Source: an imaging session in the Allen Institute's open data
# Inhibition in the visual cortex of a restless mouse: fidgets lift it, scenes shift its balance

This mouse hardly ran, but it could not keep still. About every five seconds it rocked its wheel back and forth, and nearly the whole inhibitory population of its upper visual cortex rose with the movement. For a typical cell, a fidget counted for several times more than a single flash of a picture.

Repeated pictures set the level beneath that rhythm. One of the eight held the shallower inhibitory cells at about twice their usual signal. When the pictures stopped altogether, these cells climbed higher than at any comparable stretch of the task. The mouse ignored the task for twenty minutes, yet the cells went on signalling changes of picture.

## The circuit and the experiment

Cortical inhibitory neurons fall into a few families. Parvalbumin (PV) cells inhibit the cell bodies of excitatory neurons, and somatostatin (SST) cells inhibit their dendrites. Cells containing vasoactive intestinal peptide (VIP) mainly inhibit SST cells, which inhibit them in return. Neurogliaform cells and their relatives supply slow inhibition, especially in layer 1. VIP and neurogliaform cells are concentrated near the surface, while PV and SST cells become more common below.

Here all the families carried the calcium indicator jGCaMP8s, with nothing to tell them apart. Every family name given to a recorded cell below is therefore a guess. The recording comes from the Allen Institute and covers one hour in the primary visual cortex of one adult female mouse. Eight planes, each 400 µm wide and 40 to 288 µm deep, were imaged about 9.5 times a second. They held 541 cells once unstable cells and likely duplicates between planes were set aside. "Shallow" means the 220 cells at 40–126 µm, and "deep" the 196 at 234–288 µm, roughly the bottom of layer 2/3. Activity is given as ΔF/F, the percentage change in fluorescence from a cell's baseline.

The mouse was in training on a change-detection task. A natural scene flashed for a quarter of a second every three quarters of a second, with grey between. After about ten seconds another of the eight scenes took over, and a prompt lick earned water. Early licks postponed the change. There were 278 changes and no omitted flashes.

Strongly driven cells began to rise 50–100 ms after a flash appeared and peaked at 0.3 s. Flashes excited 73% of cells and suppressed 15%. Deep cells were more often excited than shallow ones (87% against 58%) and less often suppressed (7% against 24%). Weak responses may partly belong to the neuropil, the surrounding mesh of axons and dendrites. Subtracting it in full left 50% of cells excited and 27% suppressed.

## Fidgets recruit almost every inhibitory cell

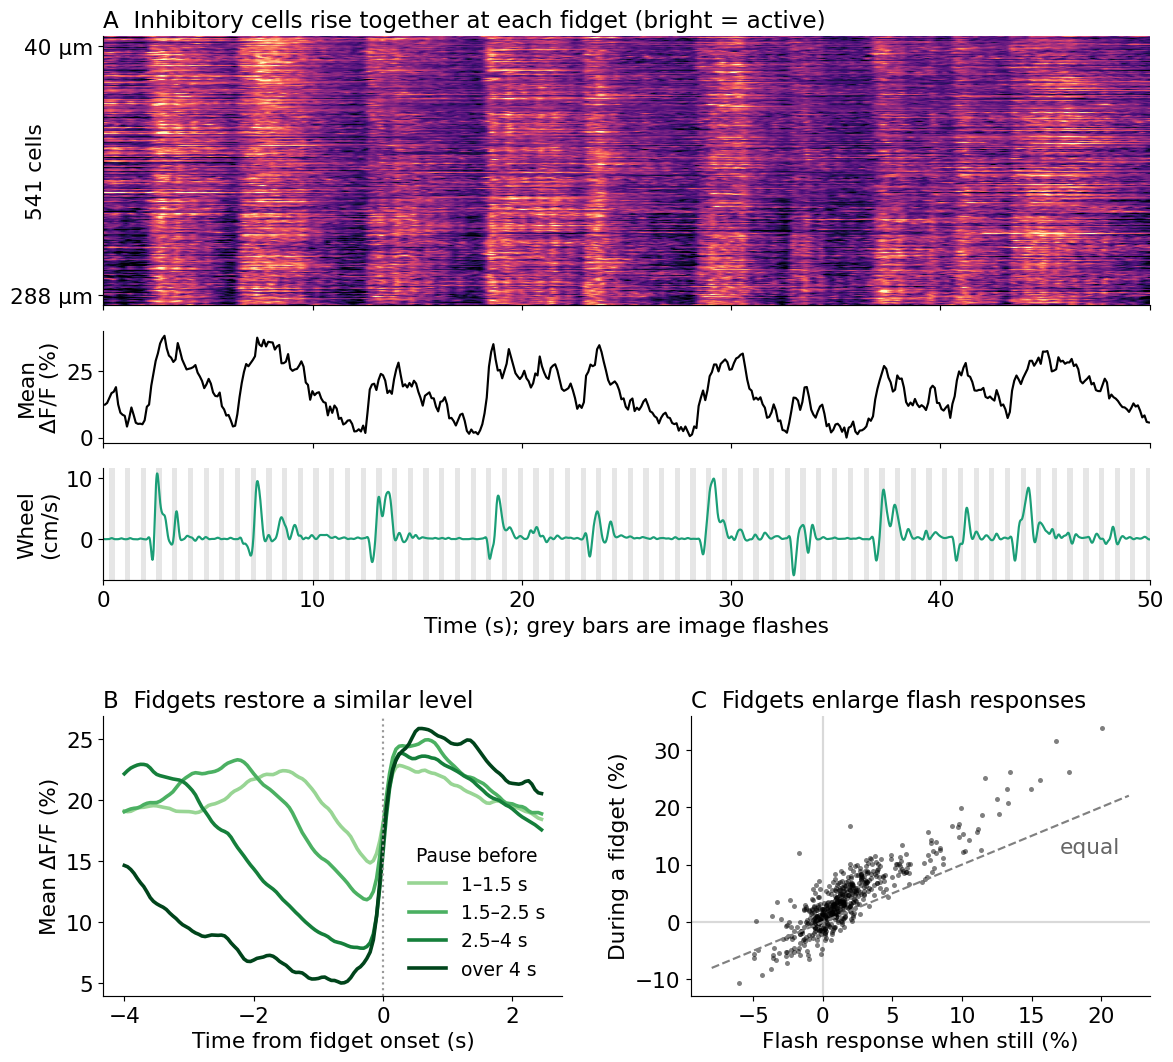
The mouse ran for only about 55 seconds in the hour, but it made nearly 700 bouts of wheel movement. A typical bout lasted 1.8 s and advanced the wheel less than 2 cm, and 72% began with a backward jerk.

These fidgets excited 517 of the 541 cells (96%) and suppressed only six. The median cell rose by 11% ΔF/F, compared with 2.3% for an average flash and 5.4% for a flash of its best scene. The rise was similar at all depths and was nearly complete 0.2 s after the wheel first moved. It began about one imaging frame before the wheel did, too small a lead to separate a motor command from sensory feedback.

Between fidgets the population ran down, producing a sawtooth (panels A and B). Mean activity sank to 15% ΔF/F in pauses of 1–1.5 s, and to 5% in pauses of more than 4 s. The next fidget restored much the same level in either case, 23% or 25%, although vigorous fidgets gave larger rises than gentle ones. Wheel movement uniquely explained 43% of the variance in mean activity from flash to flash. Scene identity explained 13%, and licks and rewards under 1%. Movement dominated the mean because it pushed nearly all cells the same way. In the median single cell, movement and scene each explained about 14%.

Movement of the brain under the microscope is an unlikely cause. It should brighten some cells and dim others, whereas these almost all brightened, whichever way the wheel first turned. With the neuropil subtracted in full, 86% still rose, and the median rise was 7% ΔF/F. The response was just as large with no licking nearby.

Excitatory neurons behave differently. In a large survey of visual cortex, fidgets excited about 26% of them and depressed 21% (Ramadan et al., 2022, eNeuro). That study defined fidgets from video and used another indicator, so the comparison is rough. Still, a near-universal rise in inhibitory activity could explain why so many excitatory cells are depressed. The probable source is a broadcast signal of movement or arousal. Cholinergic axons in visual cortex are known to signal locomotion (Yogesh and Keller, 2024, eLife), and feedback from other cortical areas could supply the fast onset.

## Fidgets also double the visual response

Among the 394 flash-excited cells, a flash evoked 2.9% ΔF/F when the mouse was still and 5.8% when it came 0.3–1.3 s into a fidget, after allowing for the fidget's own waveform. The response grew in 93% of these cells, though only by about half in the most strongly driven (panel C). The 82 flash-suppressed cells moved the other way, their dip deepening from 1.7% to 3.5%.

Movement thus enlarged whatever the flash already did to a cell. This again differs from the excitatory survey, which found that fidgets left visual responses largely alone. It resembles locomotion, which raises the activity of VIP, SST and PV cells alike during visual stimulation (Pakan et al., 2016, eLife). A likely mechanism is that movement brings cells nearer to threshold, so that excitation adds more spikes and inhibition has more spikes to remove. A calcium indicator that responds more steeply at higher activity could exaggerate the effect.

## One scene raises half the population

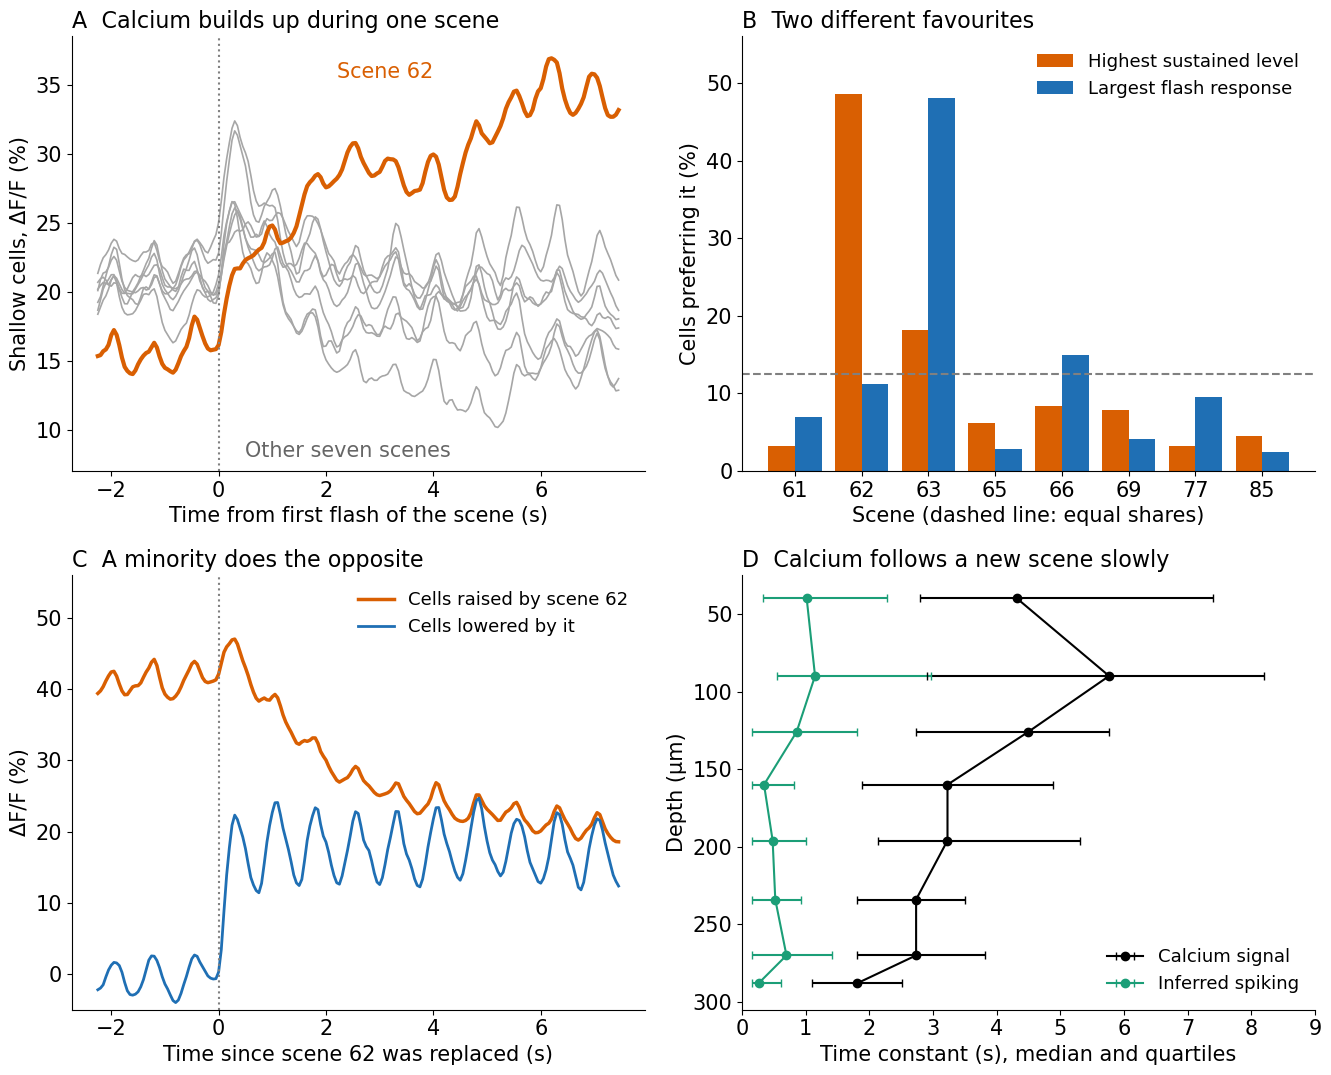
If the cells divided their preferences evenly, each scene would be the favourite of one in eight. Instead, 49% reached their highest sustained level during a single picture, number 62 in the image set. Overall it reliably raised 324 cells.

The effect was largest in the upper 200 µm. The calcium of shallow cells climbed over roughly six seconds of repeated flashes and averaged 34% ΔF/F from the fifth flash onward, against 18% for the other scenes (panel A). The raised level bridged the grey gaps, with a ripple of only about 3% ΔF/F at each flash. It exceeded the median for other scenes in 33 of this scene's 35 appearances.

The mouse moved no more during scene 62 than during the others. With the wheel still, the contrast was even sharper, 27% against 8%. The neuropil shared the preference, but 46% of cells kept it when their surroundings were subtracted in full.

The brief response to each flash had a different favourite. It was largest for scene 63 in about half the cells (panel B), or 36% after the same strict subtraction. Only 30% of cells preferred the same scene by both measures, although 53% did among the most strongly flash-driven quarter.

A minority of 54 cells was lowered by scene 62. These lay deeper (median 234 µm) and normally followed flashes strongly, at three times the population's median response. One possible explanation starts with them. SST cells favour high contrast, whereas VIP cells favour weak stimuli and are suppressed by strong ones (Millman et al., 2020, eLife). If scene 62 offered little contrast to this patch of cortex, it might drive SST cells poorly and release the other inhibitory cells they normally restrain. The pictures were not available, so this remains a guess.

When scene 62 was replaced, the minority recovered within one flash, while the majority's calcium took seconds to subside (panel C). Calcium outlasts spikes, however. In spiking inferred by removing each cell's typical decay, both groups had switched by the second flash, so the timing is compatible with a seesaw. Their spontaneous fluctuations showed no such opposition (correlation 0.12). An effect of this picture on arousal, pupil size or gaze cannot be excluded, because eye measurements were not available either.

## Calcium lingers longest in shallow cells

Slow adjustment was not confined to one scene. Among 468 cells whose level clearly depended on the picture, the time constant with which calcium approached a new level shortened with depth. The median was 4.7 s in shallow cells and 2.3 s in deep ones (panel D). A cell that was slow in the first half of the session tended to be slow in the second (rank correlation 0.68).

The population's calcium consequently held a record of recent pictures. Late in the grey gap, it identified the repeating scene 98% of the time. On the fourth flash of a new scene, it still picked out the preceding scene from the other seven 41% of the time, where chance is 14%.

Much of this memory may never reach other neurons. Cells slow to follow scenes were also slow in their spontaneous fluctuations (rank correlation 0.68), as sluggish calcium removal would predict. Inferred spiking followed a new scene in 0.9 s in shallow cells and 0.4 s in deep ones, and identified the preceding scene only 19% of the time. The depth gradient could therefore reflect how different cell families handle calcium.

That inference can also erase truly slow firing, and 257 cells followed movement with a time constant near 0.4 s while taking 2.3 s to follow scenes. VIP and PV cells are known to grow more responsive over seconds of stimulation while most SST cells weaken (Heintz et al., 2022, Nature Communications). Such gradual rebalancing may contribute, but this recording does not establish it.

## Changes register whether or not the mouse answers

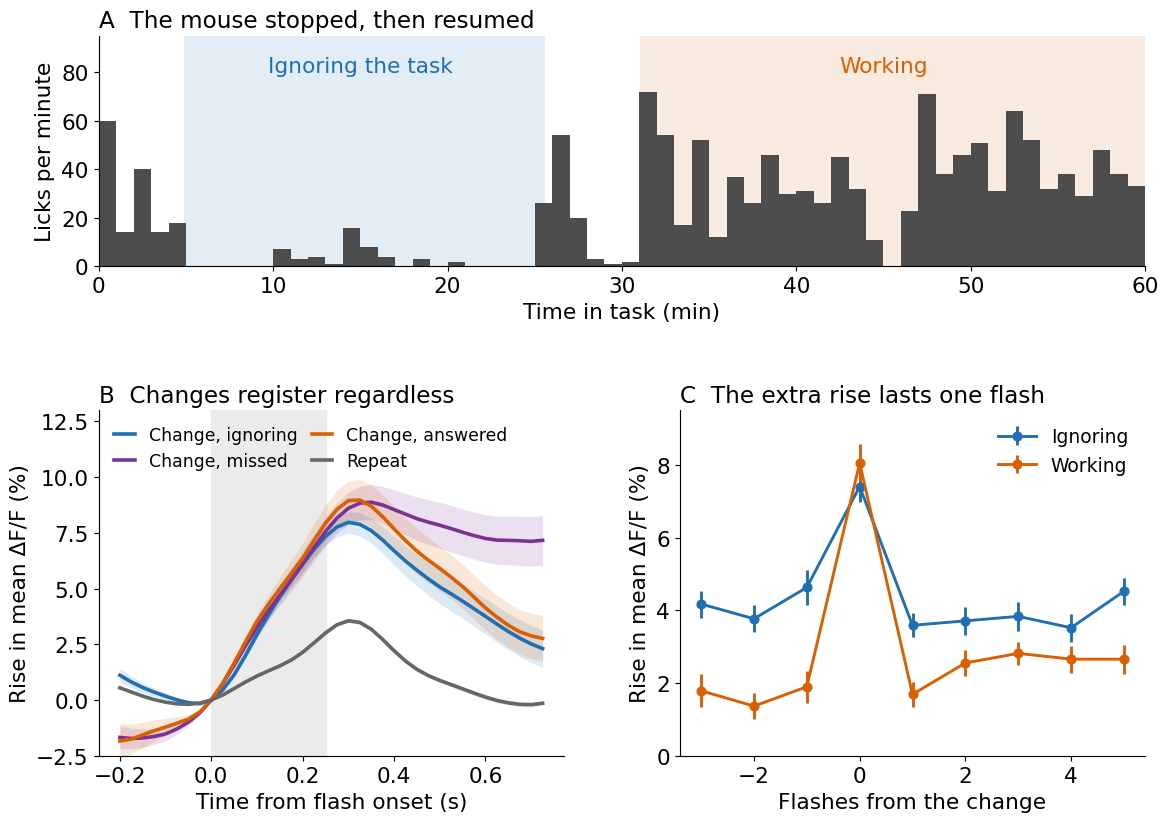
From about minute 5 to minute 26 the mouse answered 1 of 120 changes. From minute 31 onward it answered 45 of 106 (42%), while also licking at 15% of comparable repeated flashes. It fidgeted 11 times a minute in both periods, and nearly twice as vigorously while ignoring the task, so it was awake.

A changed scene raised mean activity by 7.7% ΔF/F, against 3.2% for repeats of the same scenes. The extra response was reliable in 71% of cells, and no cell showed a reliable reduction. It lasted one flash (panel C). It did not need movement, since 56 changes with neither wheel motion nor licking still evoked 7.0%.

The rise barely depended on the outcome: 7.4% while the mouse ignored the task, 7.9% for changes missed while working, and 8.2% for changes answered (panel B). The pattern of activity that marked changes during work also marked them during the idle period, ranking a change above a repeat 88% of the time. The simplest mechanism is that inputs carrying the old scene have adapted and those carrying the new one have not. The long lapse was evidently not a failure of changes to reach this cortex.

Behaviour still left marks. Answered changes started from higher activity than missed ones (24% against 16% ΔF/F), often with the wheel already moving. Of the missed changes, 40% were followed at once by a fidget, which probably explains their lingering trace. The change pattern was somewhat stronger on answered trials (66% discrimination, where 50% is chance), but equally so when the mouse licked at a repeat, so it may reflect the act of responding.

During work, the mean response to repeats nearly halved, from 4.3% to 2.4% ΔF/F, which made changes stand out more. Activity also began to rise just before flashes that could bring a change, whether or not they did, as if in anticipation. Repeat responses had been large in the first five minutes, when the mouse was also licking, so elapsed time could explain their decline as well as engagement does.

## A shared fluctuation resembles running

The cells fluctuated together, with a mean correlation between pairs of 0.28. Accounting for scenes, wheel movement, licking and slow drift reduced this only to 0.18. The remainder was almost uniform across the field: 0.22 for cells within 50 µm of each other in a plane, and 0.20 for cells more than 300 µm apart. One common fluctuation carried 22% of the remaining variance, and 96% of cells followed it in the same direction.

How strongly a cell followed it was closely related to its rise during the rare runs (rank correlation 0.70), but not to its fidget response (0.06). Running raised 98% of cells above their still level, by a median of 43% ΔF/F in shallow cells and 27% in deep ones. Fidgets slightly favoured deep cells instead, 12% against 10%.

The shared signal is probably arousal, which can vary without turning the wheel. Inhibitory subtypes are known to differ systematically in how they follow brain state (Bugeon et al., 2022, Nature). The signal need not be separate from the one behind fidgets, because cells with lingering calcium accumulate a long input and register a brief one poorly. Among equally slow cells, running no longer favoured the surface, and the shared fluctuation did go with the fidget response (0.30).

## When the flashes stop, shallow cells surge

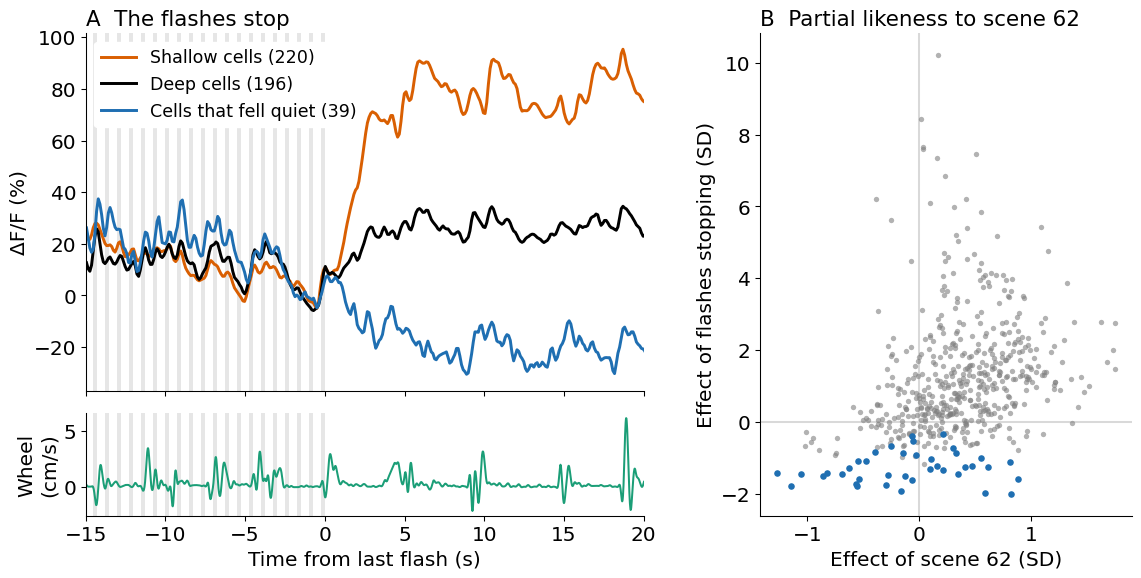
Imaging continued for 20 seconds after the last flash. Shallow cells reached half of a large rise within two seconds and then stayed near 78% ΔF/F until the recording ended. Their task average had been 20%, and their highest task stretch of the same length 68%. Deep cells rose from a task average of 14% to 27%. Across all depths, 138 cells (26%) exceeded every equally long stretch of the preceding hour. The wheel meanwhile moved about half as much as usual.

Another 39 cells fell to the bottom of their range, even as the neuropil around them brightened. They were strongly visual, with a median flash response five times that of the population. The two groups had already been distinct during the task. Fluctuations unexplained by scenes or movement correlated at 0.28 among the cells that later surged and 0.12 among those that fell quiet, but at −0.01 between the groups.

The surge partly resembled the response to scene 62 (panel B). Across cells the two patterns correlated at 0.40, more than for any other scene. Fourteen of the 39 quiet cells belonged to the minority lowered by that scene, where about four would be expected by chance. Both patterns favoured cells that followed the arousal-like signal, however, and allowing for this left a correlation of only 0.16.

In mice trained on this task, VIP cells are suppressed by familiar images and ramp up when an expected image is omitted (Garrett et al., 2020, eLife). The surge may include that ramp, although most surging cells had not been suppressed by flashes. It happened only once, and the state of the screen afterwards was not documented. In the short stimulus-free period before the task, the cells that later fell quiet were also low, yet shallow cells averaged only 19% ΔF/F. Absence of pictures is thus not sufficient. Rebound after an hour of stimulation, surprise, or a change in screen brightness could each have contributed.

## What the session suggests

In this mouse, movement raised nearly all inhibitory cells together and enlarged their visual responses. Pictures did something different, shifting the balance between flash-following cells that tended to lie deeper and cells with lingering calcium nearer the surface. The working hypothesis is that some of the flash-followers are SST cells that hold VIP and layer 1 cells in check, and that a weak scene or the end of the stream loosens that hold, letting arousal drive them higher. If so, molecular identification should find SST cells over-represented among those that fell quiet, and VIP or layer 1 types among those that surged.

